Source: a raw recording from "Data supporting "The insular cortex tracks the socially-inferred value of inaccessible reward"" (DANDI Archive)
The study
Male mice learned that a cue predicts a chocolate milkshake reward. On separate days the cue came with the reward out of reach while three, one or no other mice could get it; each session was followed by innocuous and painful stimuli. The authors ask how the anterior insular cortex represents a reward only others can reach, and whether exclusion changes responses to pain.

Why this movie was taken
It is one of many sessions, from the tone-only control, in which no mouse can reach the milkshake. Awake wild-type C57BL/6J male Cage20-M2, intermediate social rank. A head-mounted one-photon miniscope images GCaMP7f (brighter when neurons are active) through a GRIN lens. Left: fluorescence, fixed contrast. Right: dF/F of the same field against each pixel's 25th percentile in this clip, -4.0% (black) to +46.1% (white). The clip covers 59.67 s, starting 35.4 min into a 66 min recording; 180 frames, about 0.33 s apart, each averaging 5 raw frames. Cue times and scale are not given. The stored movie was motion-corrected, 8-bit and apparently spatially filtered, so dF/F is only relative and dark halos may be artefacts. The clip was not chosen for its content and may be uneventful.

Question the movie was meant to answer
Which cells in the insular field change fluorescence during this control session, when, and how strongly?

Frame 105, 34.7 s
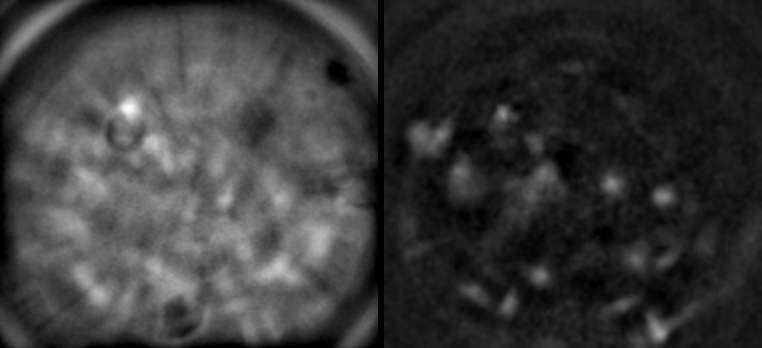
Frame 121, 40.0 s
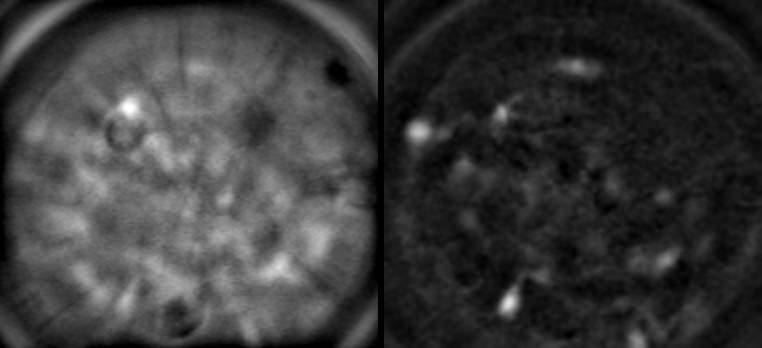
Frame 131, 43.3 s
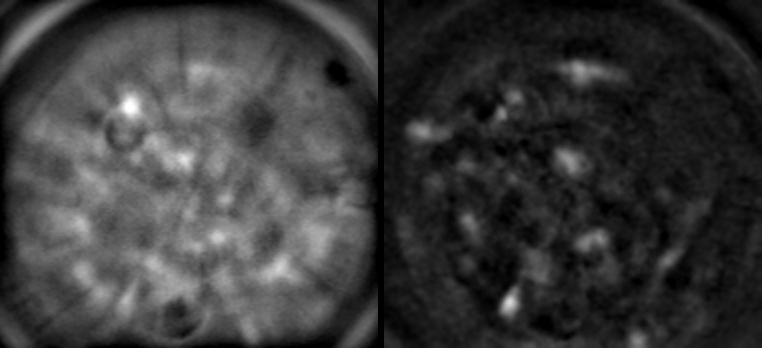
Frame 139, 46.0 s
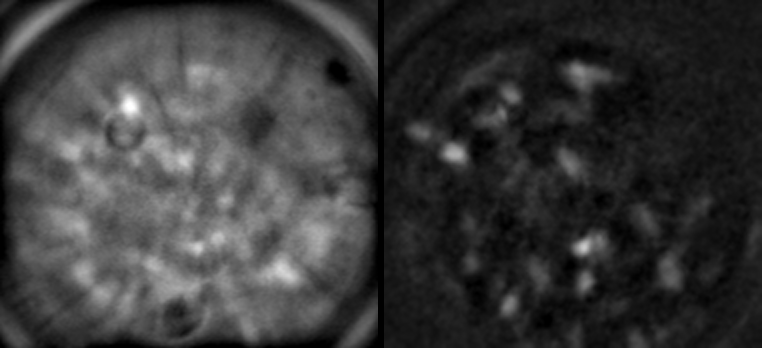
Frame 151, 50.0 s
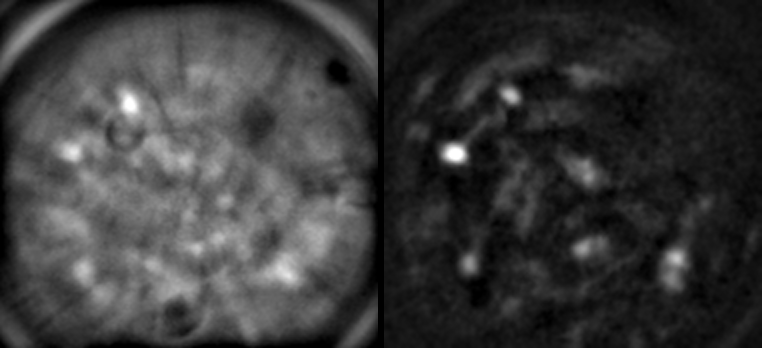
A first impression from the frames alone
Dark, soma-sized troughs at sites that burst several seconds later. Seen: between about 34 and 39 s, two compact dark patches sit at or below the bottom of the dF/F scale. One, which the notes treated as the disc's flank, appears to lie on the upper central neuron, which brightens at 41.7-42.3 s. The other, clearest at 35.7-37.3 s, lies close to the lower-centre pair that brightens at 43-45 s. The first persists as the disc fades, and neither has a strongly bright neighbour at the time, so a simple halo fits poorly. Inference: a quiet or suppressed period may precede renewed firing, through rebound or release from inhibition. Alternatives are reduced neuropil light, a baseline set above true rest, or slight focus drift. GCaMP fluorescence cannot directly show inhibition.

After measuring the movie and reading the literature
Dark patches are probably resting cells, not suppressed ones
Two spots that look abnormally dark before lighting up are busy nerve cells that have faded to their lowest level in the minute, and they most likely look dark because the display's zero was set partly from times when those cells were active.

Tests that could not be run come first: unfiltered data, the rest of the session and any direct measure of inhibition are missing, and trough B had too little quiet time for the pre-burst test. At trough A that test came out against my reading: quiet time before bursts is 4.3% darker than other quiet time, although the comparison time includes the tail of an earlier decline.

Two of two dark patches are there. They are the deepest in the field at 34-39 s, about -5% on average, and lie on, or within about 4 pixels of, cells that brighten again from about 38-40 s. The reader was right to place the first on a cell. Only one of the two later lower-centre cells has a trough.

The right panel is measured from each pixel's own 25th percentile over one minute. A cell active for half or more of that minute has a zero above its floor and looks dark when it stops. Here fluorescence falls slowly, levels off, then rises. In the undivided image the two main sites stay 14 and 18 counts brighter than their surround. Fits made before the window predict the level inside it at five of six points checked. With a 10th-percentile zero the troughs shrink to about -1%. The excerpt and its percentile zero could therefore have produced the appearance. Averaging five raw frames could not, since the troughs last seconds; the authors' spatial filtering might contribute near the disc.

In six of six movies, sites active longer have deeper troughs. Simulated traces with no suppression reach -6% in 9% or 36% of runs for 3-8 s or 8-15 s decays, but in none with 2-3 s decays. A and B are still deeper than their activity predicts, by 2.1 and 1.6 residual SDs.

Pre-burst quiet was not generally darker: 143 of 310 sites were lower, median +0.2%. The test found inserted dips of 1, 2 and 4%, recovering about half their size. This counts against a general dip of 2% or more in these six clips, not against dips in single cells.

Other evidence against me: one side point ends 5 counts below its fit, probably light from the fading disc; both cells correlate negatively with the disc over the clip; and mean site signal is lowest, narrowly, at 36-39 s.

Seen: dark patches at the clip's floor after a decline. Inferred: the floor is rest. Untested: why firing waned and returned. The nearest opened paper, PMC7815594, already explains negative deflections from a raised baseline; passages searched in the source make no pre-burst claim. Nothing new is established.

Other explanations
1. Suppression, then rebound or release (about 5%). For: A's pre-burst level is 4.3% lower, and a burst follows within 8 s in 145 of 251 troughs while a burst end precedes in 90 of 250 (a check counts, summed). Against: a simulation without suppression gives the same direction, 95 of 99 against 52 of 100, though not the same proportions. Over six movies the pre-burst quiet level is not lower: median +0.20%, 143 of 310 sites negative. Dips injected before event detection are found: 1% gives -0.41 (185 of 306 negative), 2% -1.01 (207 of 293), 4% -2.18 (200 of 240). Recovery is only about half the injected size. The test counts against a general dip of 2% or more; it cannot exclude dips in single cells, and it gave no result at trough B (too few quiet frames).

2. Halo or spill-over from the disc (about 10% as main cause of trough A, likely at (90,85)). For: (90,85) follows the disc at r = 0.90 over 24-40 s; over the whole clip A and B correlate negatively with it (-0.73 and -0.55). Against a negative halo: within 24-40 s the correlations are positive (0.58, 0.56), and A is lowest after the disc has faded, not at its 23 s peak.

3. Neuropil loss, motion or focus (about 5%). Median surround is 1.4 counts (A) and 0.7 counts (B) below its clip median and shift is small. Axial focus cannot be measured.

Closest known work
Nearest opened: PMC7815594 (passages; Curse of Negativity). Same: tonic activity seen through a slow indicator gives a high baseline, and pauses appear as negative deflections. Different: zebrafish and simulated data, no pre-burst claim. What is left as new here: nothing established; only this instance.
PMC8032960 (passages; abstract): choice of F0 method strongly changes interpretation of calcium traces; different preparation, about event detection.
PMC7842953 (passages): large structured background and overlapping signals in one-photon microendoscopy; methods paper.
PMC12132339 (source, passages): event-locked inhibition, not pre-burst troughs.
PMC9452502 (abstract only): spontaneous insular activity after nociceptive stimulation; no trough claim seen.

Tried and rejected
- Negative halo: disfavoured by the 24-40 s correlations, but the whole-clip correlation with the disc is negative, so not excluded.
- Lateral drift or global dimming: none large enough.
- Field-wide quiet state: mean site signal at 36-39 s is the lowest 3 s bin of the clip, 4.1%, but only just (others 4.3-6.1%). Weak; a small shared component is not excluded.
- Trough-to-burst counts as evidence of coupling: the positive-only simulation gives the asymmetry too, matching direction only.
- Pooled pre-burst test: p = 0.043 in the direction opposite to suppression; not interpreted, since sites within a movie are not independent. The same simulation gives a -0.28% bias, so the test is not perfectly centred.
- My first injection added dips after event detection and was too generous; a check replaces it.
- Not possible here: unfiltered raw movie, whole session, neuropil demixing, voltage or two-photon recording.

